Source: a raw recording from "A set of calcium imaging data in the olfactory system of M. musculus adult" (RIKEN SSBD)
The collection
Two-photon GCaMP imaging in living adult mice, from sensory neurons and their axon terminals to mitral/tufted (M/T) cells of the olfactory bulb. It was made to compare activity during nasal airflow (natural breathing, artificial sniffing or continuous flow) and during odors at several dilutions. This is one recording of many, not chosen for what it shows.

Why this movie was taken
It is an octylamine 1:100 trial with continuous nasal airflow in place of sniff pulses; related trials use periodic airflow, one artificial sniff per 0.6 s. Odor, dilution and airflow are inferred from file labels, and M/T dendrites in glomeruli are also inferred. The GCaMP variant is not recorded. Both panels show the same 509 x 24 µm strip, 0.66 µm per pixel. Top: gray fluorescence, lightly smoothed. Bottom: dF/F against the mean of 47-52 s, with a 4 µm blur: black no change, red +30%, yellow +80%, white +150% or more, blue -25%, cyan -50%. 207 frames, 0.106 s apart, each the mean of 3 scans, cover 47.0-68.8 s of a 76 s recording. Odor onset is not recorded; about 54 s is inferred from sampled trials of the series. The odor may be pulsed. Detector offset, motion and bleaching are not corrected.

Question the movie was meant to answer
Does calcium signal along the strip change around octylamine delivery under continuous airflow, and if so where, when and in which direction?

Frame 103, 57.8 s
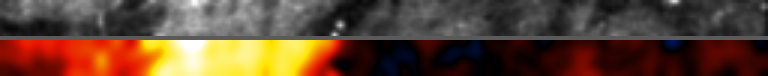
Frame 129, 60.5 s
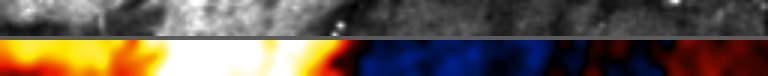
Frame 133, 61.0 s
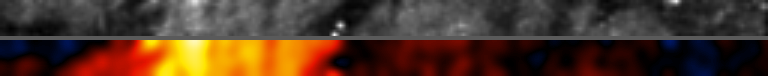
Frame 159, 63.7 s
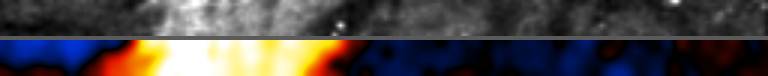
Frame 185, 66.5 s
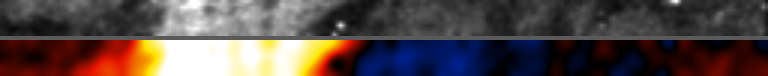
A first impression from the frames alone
A strongly excited glomerulus drops below rest at pulse end, before its neighbour rebuilds. Seen: the end patch goes from about 84% above its mean to about 25% below within about 1 s and returns near the mean by about 65.3 s. It is already clearly suppressed at 61.3 s, when the neighbour is near its post-pulse minimum, and it recovers while the neighbour is at its maximum. That order argues against inhibition that simply scales with the neighbour's current activity. Inference: a pause or depression of sensory release after strong drive, slow intraglomerular inhibition, or post-excitatory hyperpolarization. A fall below rest implies ongoing calcium activity before odor, if focus held.

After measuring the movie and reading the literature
Odor-driven glomerulus undershoots rest after odor ends
When a train of odor pulses ends, one strongly excited, glomerulus-like patch of a mouse olfactory bulb falls below its resting calcium signal for about 4 seconds in 3 of 3 trials, while its even more strongly excited neighbour does not; the cause was not tested.

What would settle the cause could not be run: no input imaging, drug, blank, other dilution or flow trace comes with these three trials. What is seen is narrower than a rule about glomeruli.

One bright patch at the left end of the strip, probably a glomerulus (inferred), is strongly driven by octylamine. When the odor train stops it falls below rest in 3 of 3 trials, to -30.0, -30.4 and -32.5%. In the main trial it is +83% at 60.55 s, below zero by 61.18 s and back at rest at 65.4 s. All 11 frames of the dip window and all 11 columns are below anything before odor. Raw gray shows it too, about -55%, with depth uncertain because black level is unknown. Averaging three scans or blurring cannot make a 4 s dip. A slow local landmark movement exists, but its time course does not match.

The reader's order holds in the main trial: the dip begins near the neighbour's minimum and recovers while the neighbour is high. Afterwards both rise together (rho 0.67, 0.92, 0.95), though the first 1.7 s of the main trial is anticorrelated (-0.64). The neighbour's current activity is thus a poor explanation. The 'pulse' is really a train at 1.67 Hz of about 6 s.

The two periodic trials show that airflow goes on, since right-hand regions keep pulsing. The patch's own sniff amplitude falls from 28 and 25% to 6 and 7%. Yet much of this reflects lower fluorescence: relative to current brightness it halves (28 and 26 to 12 and 15%) and has recovered by 61.7-62.95 s, while the mean is still low. This goes against a simple whole-dip loss of input and keeps slow inhibition and hyperpolarization open. The neighbour never undershoots (0 of 3), its sniff amplitude is not below its pre-odor value, and rebounds on the right are partial.

A fall below rest needs ongoing activity; glomeruli have basal, partly airflow-driven calcium (PMC13116878). Suppressed M/T calcium usually accompanies suppressed glutamate (PMC8059884), which slightly favours reduced sensory drive. Suppressive responses survive GABA-B block (PMC8578712), which disfavours that one form of presynaptic inhibition.

The likely source paper was not available. Nearest opened is PMC8059884. What remains as new is a seconds-long undershoot after strong excitation in one patch, a modest case of known suppression, with the mechanism untested.

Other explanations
1. Slow inhibition of M/T tufts within the glomerulus (0.3). For: a tonic fall that outlasts recovery of the relative sniff response (2 of 2 periodic trials). Against: no direct test. A GABA-B presynaptic form is less favoured: GABA-B block left suppressive M/T responses during odor (PMC8578712).
2. Post-excitatory hyperpolarization (0.12). For: follows strong firing; also fits a tonic fall. Against: about 4 s long; the neighbour, with larger dF/F, undershoots in 0 of 3 trials, although remaining drive could hide it.
3. Lateral inhibition following the neighbour's current activity (0.04). Against: sniff-averaged signals rise together after offset (rho 0.67, 0.92, 0.95). For: anticorrelated in the first 1.7 s of the main trial (-0.64), but not in the periodic ones (0.10, -0.09). A delayed effect is open.
4. Inhibition from rebounding right-hand glomeruli (0.04). Against: rebound about +16% (gray) in the main trial and about +91 and +84% in the others, with equal dips.
5. Flow or valve transient (0.05). Right blocks keep pulsing, but flow rhythm does change in the odor window and no flow trace exists.
6. Focus, motion, bleaching, blood absorption or display processing (0.05 together). Against: locality, speed, recovery, 3 of 3 repeats; a slow local focus change is present.

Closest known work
Nearest opened: PMC8059884 (passages): glomerular M/T glutamate and calcium; suppressive M/T calcium nearly always with suppressed glutamate, OSN adaptation among proposed causes. Same: below-rest suppression in glomeruli. Differs: window ends 0.5 s after odor. Left as new: a below-rest phase of about 4 s after strong excitation, in one patch.
PMC8578712 (opened, passages): suppressive M/T responses persist under GABA-B block; during odor.
PMC4585128 (opened, passages): peripheral habituation after 30 s odor; reduced test responses, recovery in minutes; my terms found no undershoot.
PMC3578271 (opened, passages): glomerular regions 87% ON, 11% INHIBITED, 2% OFF; OFF is like the right-hand rebound; no undershoot after excitation in passages read.
PMC13116878 (opened, passages): basal glomerular calcium, partly airflow-driven; explains how a fall below rest is possible.
PMC6397952 (opened, passages): M/T spiking selective for concentration decrements.
PMC6597857 and PMC6175855, opened at passages, less close.
PMC4994068 (not opened; abstract): presynaptic GABA and temporal contrast in fly OSNs.

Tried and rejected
Withdrawn after a check: that sniff response 'nearly vanishes' because input stops (about half remains relative to current fluorescence); that the neighbour shares the loss (it does not, compared with its pre-odor amplitude); that undriven regions rebound in general (in trial 36, 3 of 5 right blocks exceed their pre-odor amplitude range or mean at 61.1-62.35 s clearly: 370-430, 430-490, 520-570 px; in trial 35 only the first two; none pulse in the main trial, where right blocks are at -4 to -17%).
Rejected: gray depth of -55% as exact (unknown black level); whole-strip motion; total airflow stop; scaling with the neighbour's current activity. End-patch registration jumps of about 81 px during the dip are failed matching of a dim patch.
Not testable: scaling with prior drive, blank, other animals, calcium-independent channel.
Display and averaging: each frame is a mean of 3 scans at about 9.4 Hz, fast enough for a 1.67 Hz rhythm, so averaging cannot make a 4 s dip. Blur and dF/F scaling change depth, but the dip is in raw gray too. The single 24 µm plane could be affected by focus, and the excerpt ends at 68.8 s, so the late rise is not followed. Resting-brightness correlation with the dip (rho -0.86 to -0.91) is partly forced by the unsubtracted offset.

